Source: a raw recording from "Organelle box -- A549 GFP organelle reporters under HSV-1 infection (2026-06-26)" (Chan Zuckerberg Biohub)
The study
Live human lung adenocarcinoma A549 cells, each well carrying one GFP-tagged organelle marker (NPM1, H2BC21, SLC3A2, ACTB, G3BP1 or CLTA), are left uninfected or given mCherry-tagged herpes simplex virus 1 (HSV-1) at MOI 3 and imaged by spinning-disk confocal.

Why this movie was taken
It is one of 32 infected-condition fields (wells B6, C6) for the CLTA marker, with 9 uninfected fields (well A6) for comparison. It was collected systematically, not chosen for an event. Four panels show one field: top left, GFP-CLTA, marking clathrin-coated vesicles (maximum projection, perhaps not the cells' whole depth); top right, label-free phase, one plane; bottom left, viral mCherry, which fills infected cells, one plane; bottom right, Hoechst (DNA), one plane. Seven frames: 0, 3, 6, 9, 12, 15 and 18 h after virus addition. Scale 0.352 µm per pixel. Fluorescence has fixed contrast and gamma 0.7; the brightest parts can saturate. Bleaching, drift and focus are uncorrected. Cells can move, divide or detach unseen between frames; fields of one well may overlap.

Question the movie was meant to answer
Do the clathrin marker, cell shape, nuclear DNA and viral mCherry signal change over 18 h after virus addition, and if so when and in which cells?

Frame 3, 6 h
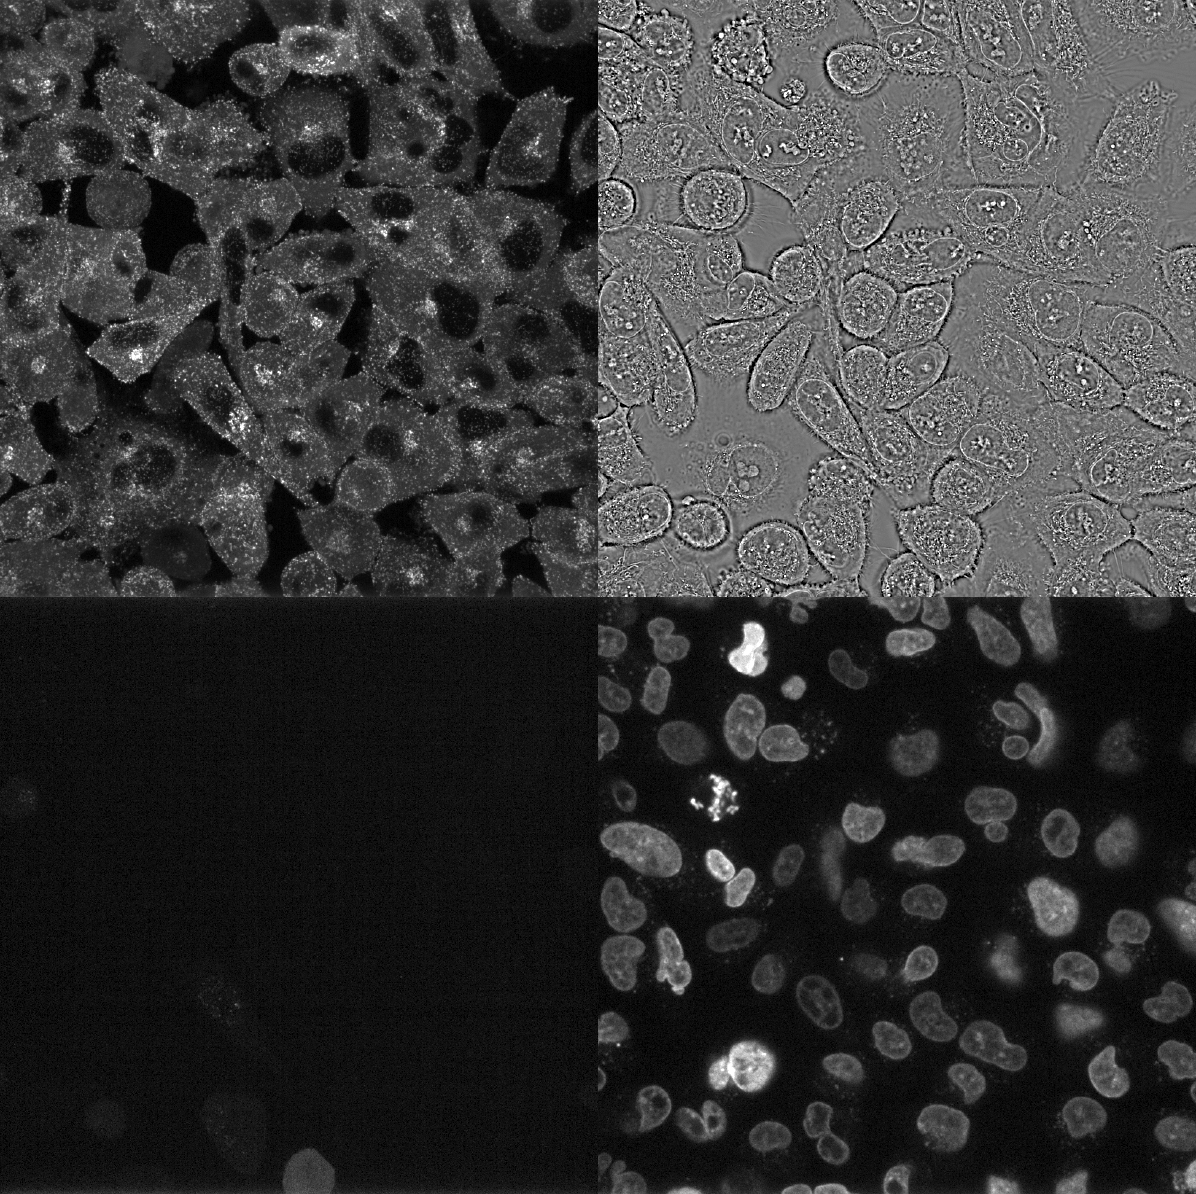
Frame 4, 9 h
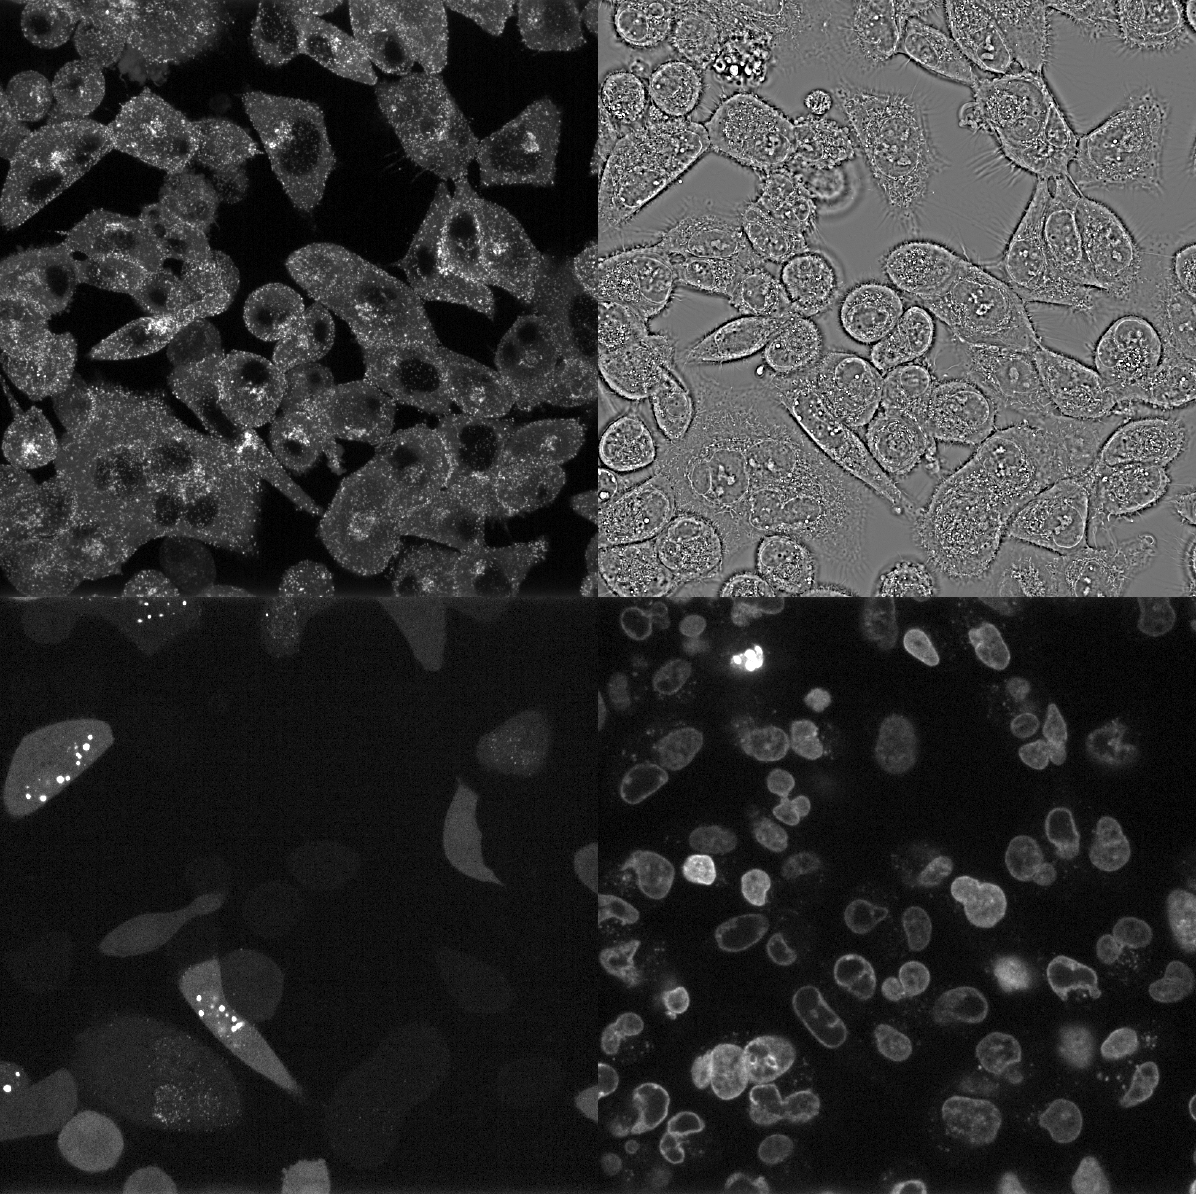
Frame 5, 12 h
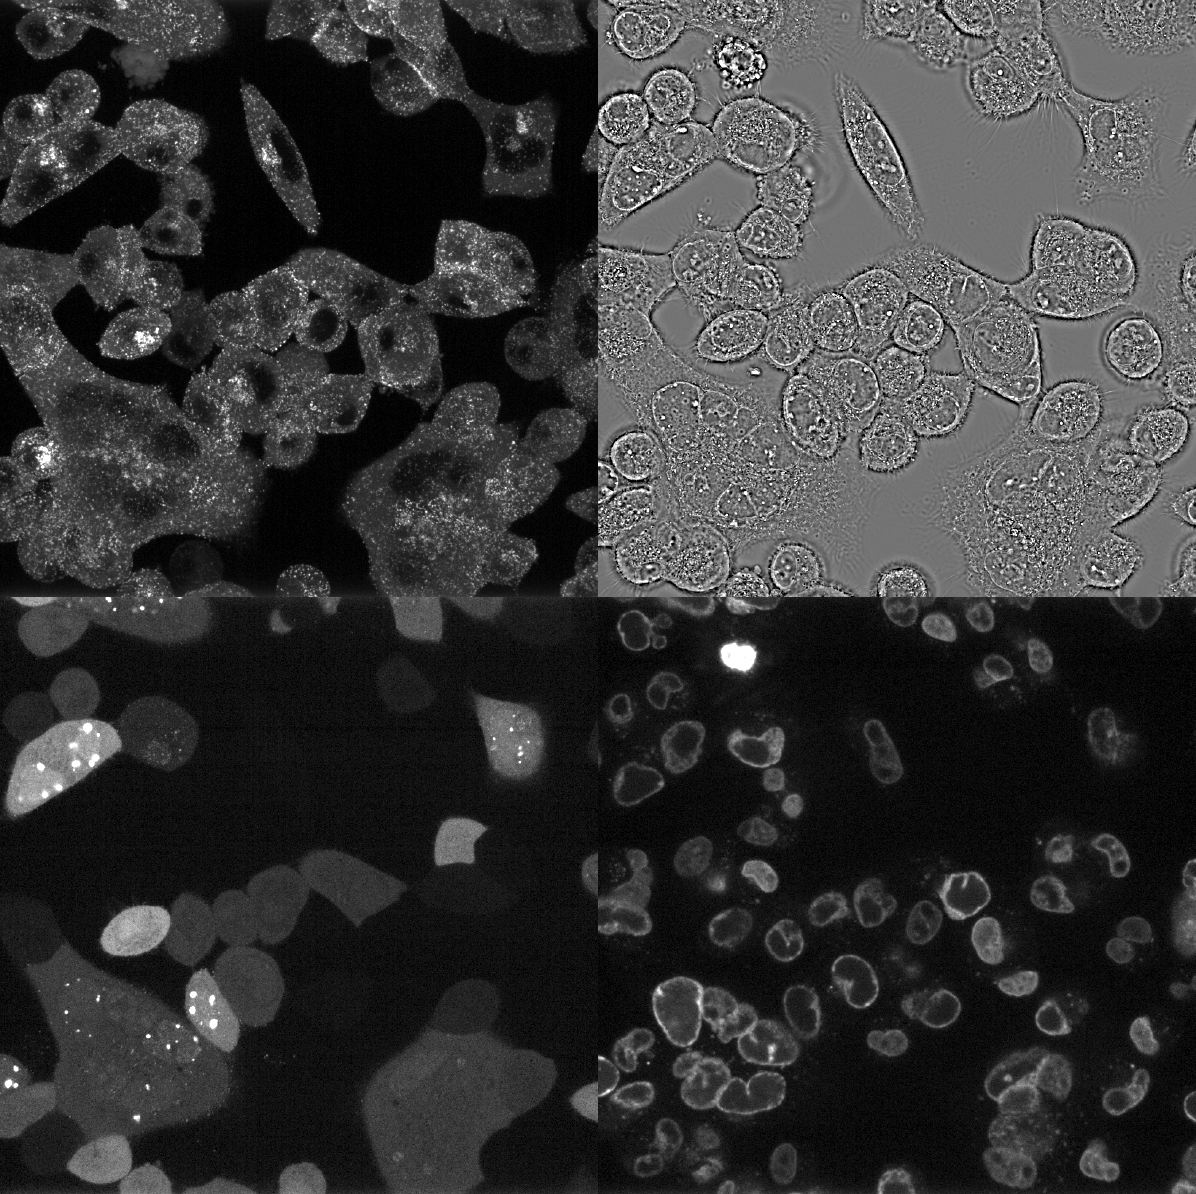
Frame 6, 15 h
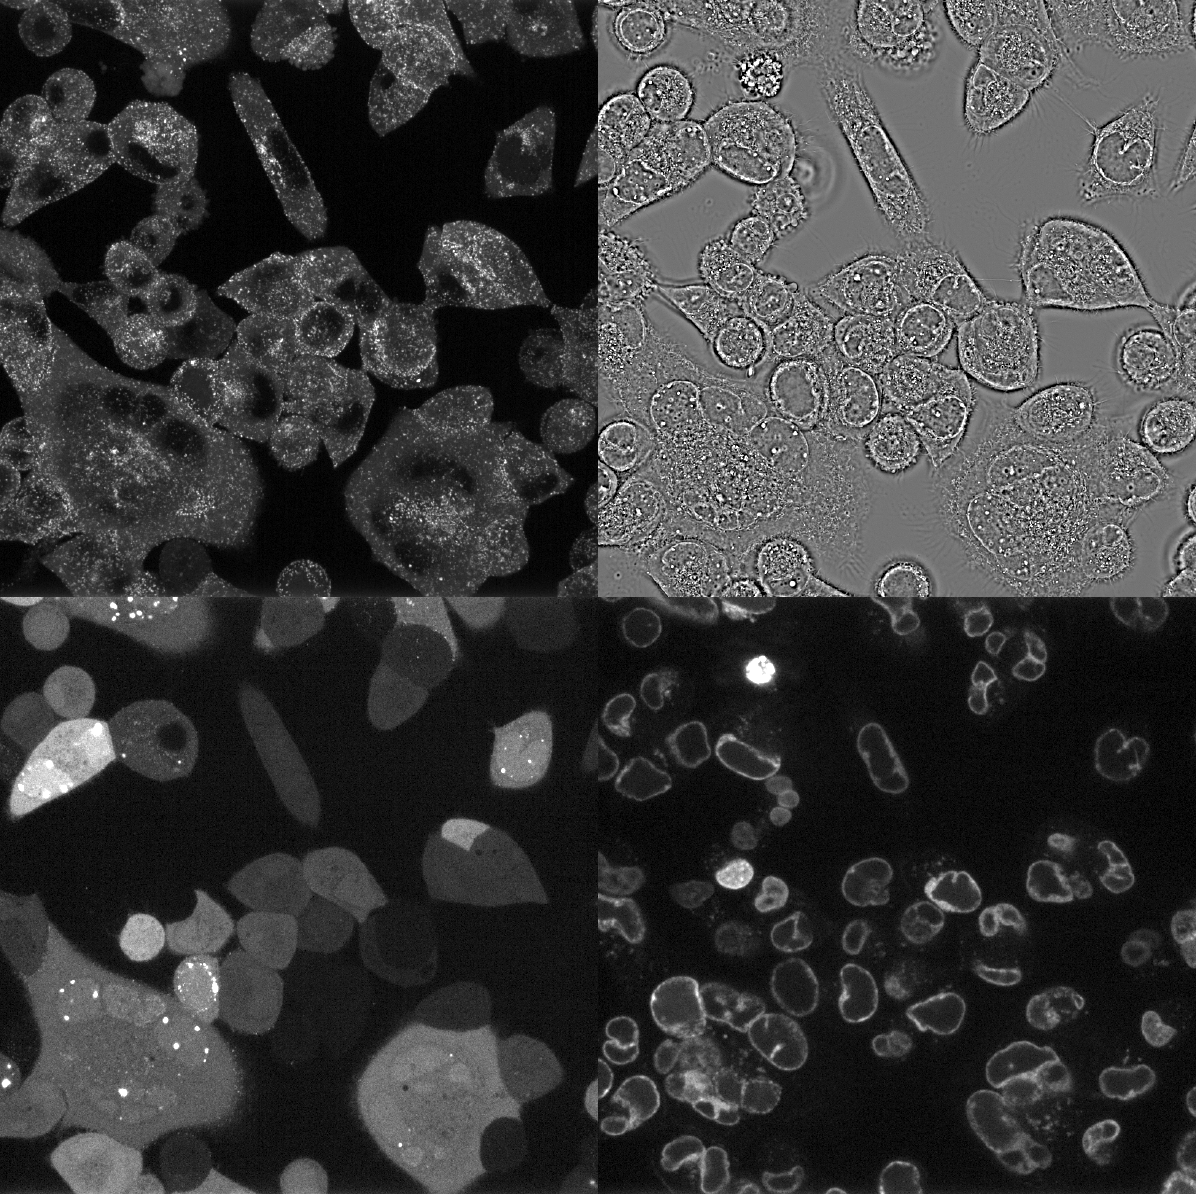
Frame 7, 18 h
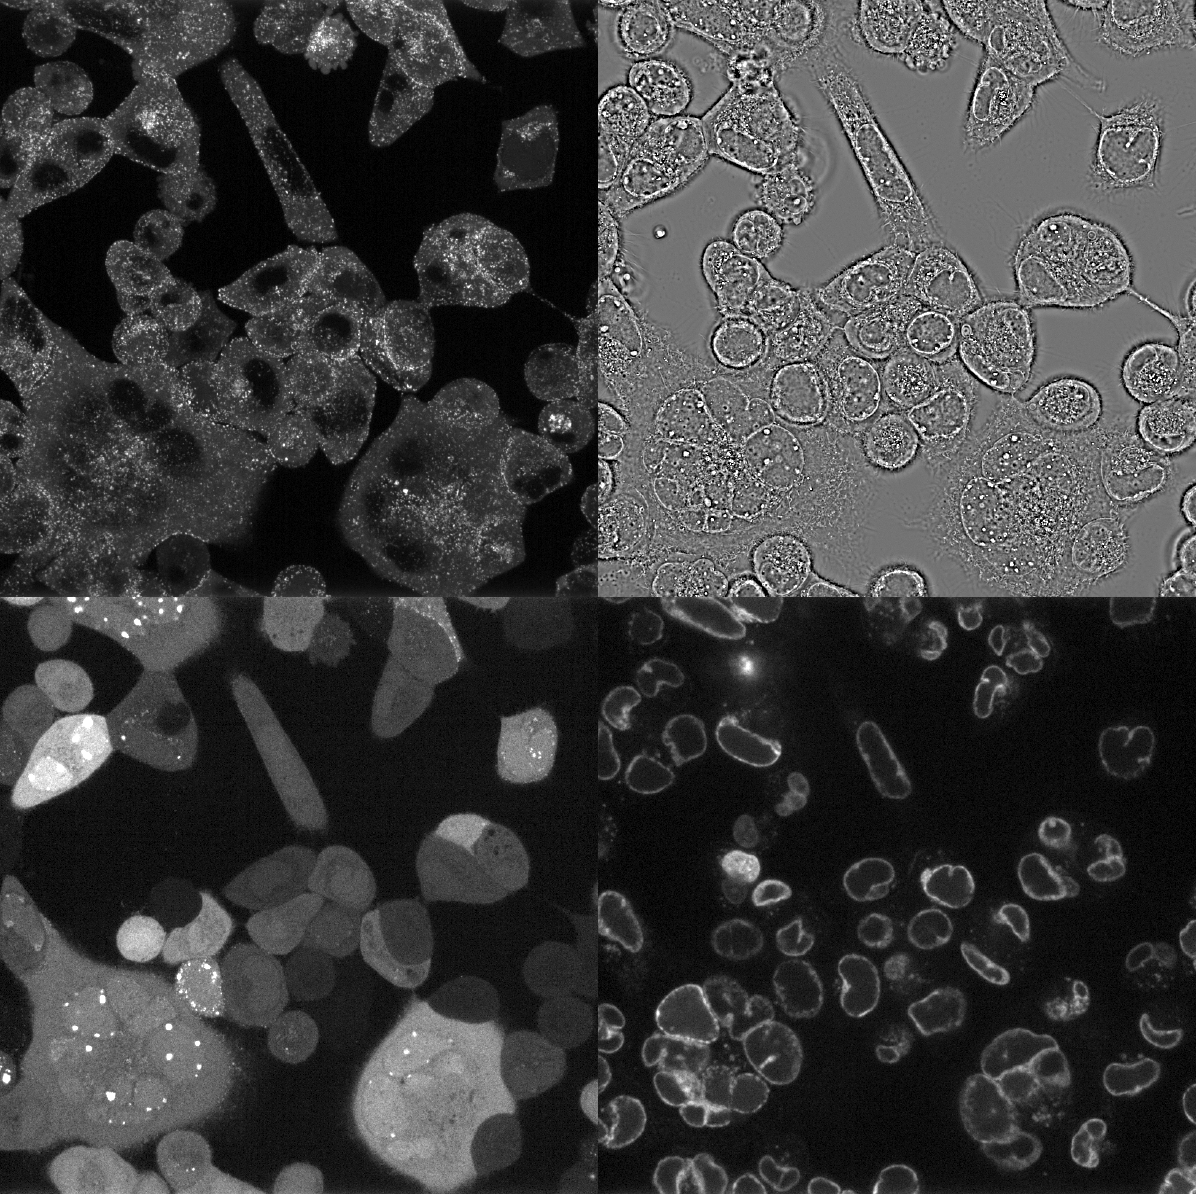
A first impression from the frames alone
Rimmed nuclei form a rosette around a clathrin-containing centre. Infected nuclei in the left syncytium are arranged around a granular, nucleus-free centre with clathrin puncta, and the arrangement persists from 15 to 18 h. Random mixing would not favour a ring. A shared microtubule-organising centre that pools Golgi and endosomal membrane, and perhaps viral envelopment, is a plausible guess. If so, a syncytium may build one common assembly site for many nuclei.

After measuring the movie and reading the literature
Fused infected cell's nuclei circle granular cytoplasm
In one of five giant cells examined after herpes infection, the nuclei sit in a ring around a granular patch of cytoplasm holding clathrin spots; the other four are open crescents or chains, and nothing here shows what holds the nuclei in place.

The tests that would decide the interpretation (centrosome, microtubule, Golgi or viral envelope labels, or microtubule drugs) cannot be run on these movies. The test that could be run, nuclear order against random packing across syncytia, supports a ring in 1 of 5 and came out against it in 4 of 5.

In that one syncytium the arrangement is real. Rimmed nuclei enclose granular cytoplasm at 15 and 18 h, and already at 12 h, in the Hoechst and phase planes. The gap is 5.5-6.7 µm in radius with nuclei in 97-100% of directions. Diffuse GFP there matches outer cytoplasm (329 against 333; nuclei 192), so it is not a nucleus out of focus. Randomly packed, turned ellipses at similar density reached the gap in 2 of 207, 1 of 236 and 0 of 237 runs; without density matching, in 5, 16 and 6 of 400. These are three views of one cell chosen for its ring, so the figures overstate the case.

Clathrin spots lie in the centre but are not confined to it: 9.75 per 100 µm² against 7.94 outside at 18 h. After moving and resizing the sampled disc, enrichment is robust at 18 h, weak at 15 h and absent at 12 h, although the whole 12 h gap was somewhat richer. The ring thus precedes robust clathrin enrichment, which gives no support to clathrin membrane drawing nuclei in.

The right syncytium and one large syncytium in each of three other infected movies are open crescents or chains. Phase granularity beside the nuclei is clearly raised in 4 of the 5 syncytia, but not robustly in B6_8. Clathrin scaled for thickness is robustly raised only in the left one; projection through thicker cytoplasm may explain the raw excess elsewhere. Two uninfected movies have no comparable syncytia, yet cells there keep bright clathrin beside nuclei, so such a zone is normal.

My inference is that nuclei brought together by fusion crowd around the ordinary perinuclear organelle zone, closing into a ring in one cell perhaps through the positions of the fusing partners. Pure chance and fusion geometry remain a serious rival (about 35%). A common assembly site is unsupported: viral mCherry is not concentrated in the gap.

The record reports none of this, and no paper exists. Rosette-like clustering of nuclei is already in print for varicella-zoster syncytia (PMC4038623), and central clumping for spike-driven syncytia (PMC8104966). What is left as new is one HSV-1 syncytium followed over time with clathrin at its centre: a new case of a known kind.

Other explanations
1. Fusion geometry and chance: between 9 and 12 h the left mCherry outline enlarges and contains more nuclei. Partners joining from several sides could trap a gap without an organiser. For: 4 of 5 syncytia show no excess, and a gap this size arises in 5-16 of 400 unmatched null runs. Against: packing-matched runs seldom reach it (0-2 of 207-237), and it lasts 12-18 h. About 35%.
2. A shared microtubule-organising centre pooling Golgi/endosomes as one viral assembly site (first reader). For: granular centre and a clathrin rise at 18 h in 1 cell. Against: spots are almost as dense outside (7.94 against 9.75), viral mCherry is not concentrated there (105 against 83 outer and 116 over nuclei), and no robust clathrin excess in 4 of 5. Decisive tests cannot be run. About 7%.
3. Plane or projection artefact: under 5% for the ring, since two single planes and the GFP projection agree. For clathrin the maximum projection adds puncta from thicker cytoplasm, and this probably explains the raw excess in the other syncytia.

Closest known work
Nearest: PMC4038623 (opened). Varicella-zoster virus fusion mutants gave 'a rosette-like clustering of nuclei in the center of the syncytia' in melanoma cells; gH co-localised with TGN46 beside nuclei. Same: alphaherpesvirus syncytium, rosette of nuclei. Different: VZV mutants, fixed cells; the passages read describe no clathrin-containing centre. Left as new: one HSV-1 A549 syncytium followed for 12-18 h with clathrin at the centre.
PMC8104966 (opened): in larger SARS-CoV-2 spike/ACE2 syncytia nuclei 'clump in center of syncytium'. Same: central gathering after fusion. Different: no viral infection in that assay, a clump rather than a ring.
PMC4379555 (opened): HSV-1 gD and gH/gL are internalised to a juxtanuclear compartment in transfected cells and directed to assembly sites. Same: juxtanuclear membrane in HSV-1 biology. Different: no nuclear rosette in the passages read.
PMC3447744 (not opened; search opening only): human cytomegalovirus nuclei wrap around a juxtanuclear assembly compartment. Different virus, single kidney-shaped nucleus.

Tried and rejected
Automatic mCherry/Hoechst thresholding did not isolate cells or touching nuclei, so hand polygons and ellipses were used. Automatic puncta and phase peaks in a check fell outside some cells and were discarded. The rigid-disc null was too strict and had only 5 matched runs for C6_9; it was replaced by the turned-ellipse null, now run on all five syncytia. The single-disc patch test was repeated with moved and resized discs and extended to B6_8, which came out negative for clathrin. A whole-field puncta index (3.4-4.8 uninfected, 2.8-3.8 infected) does not test individual syncytia. PMC3562845 was not available; no searches were left for a last query.

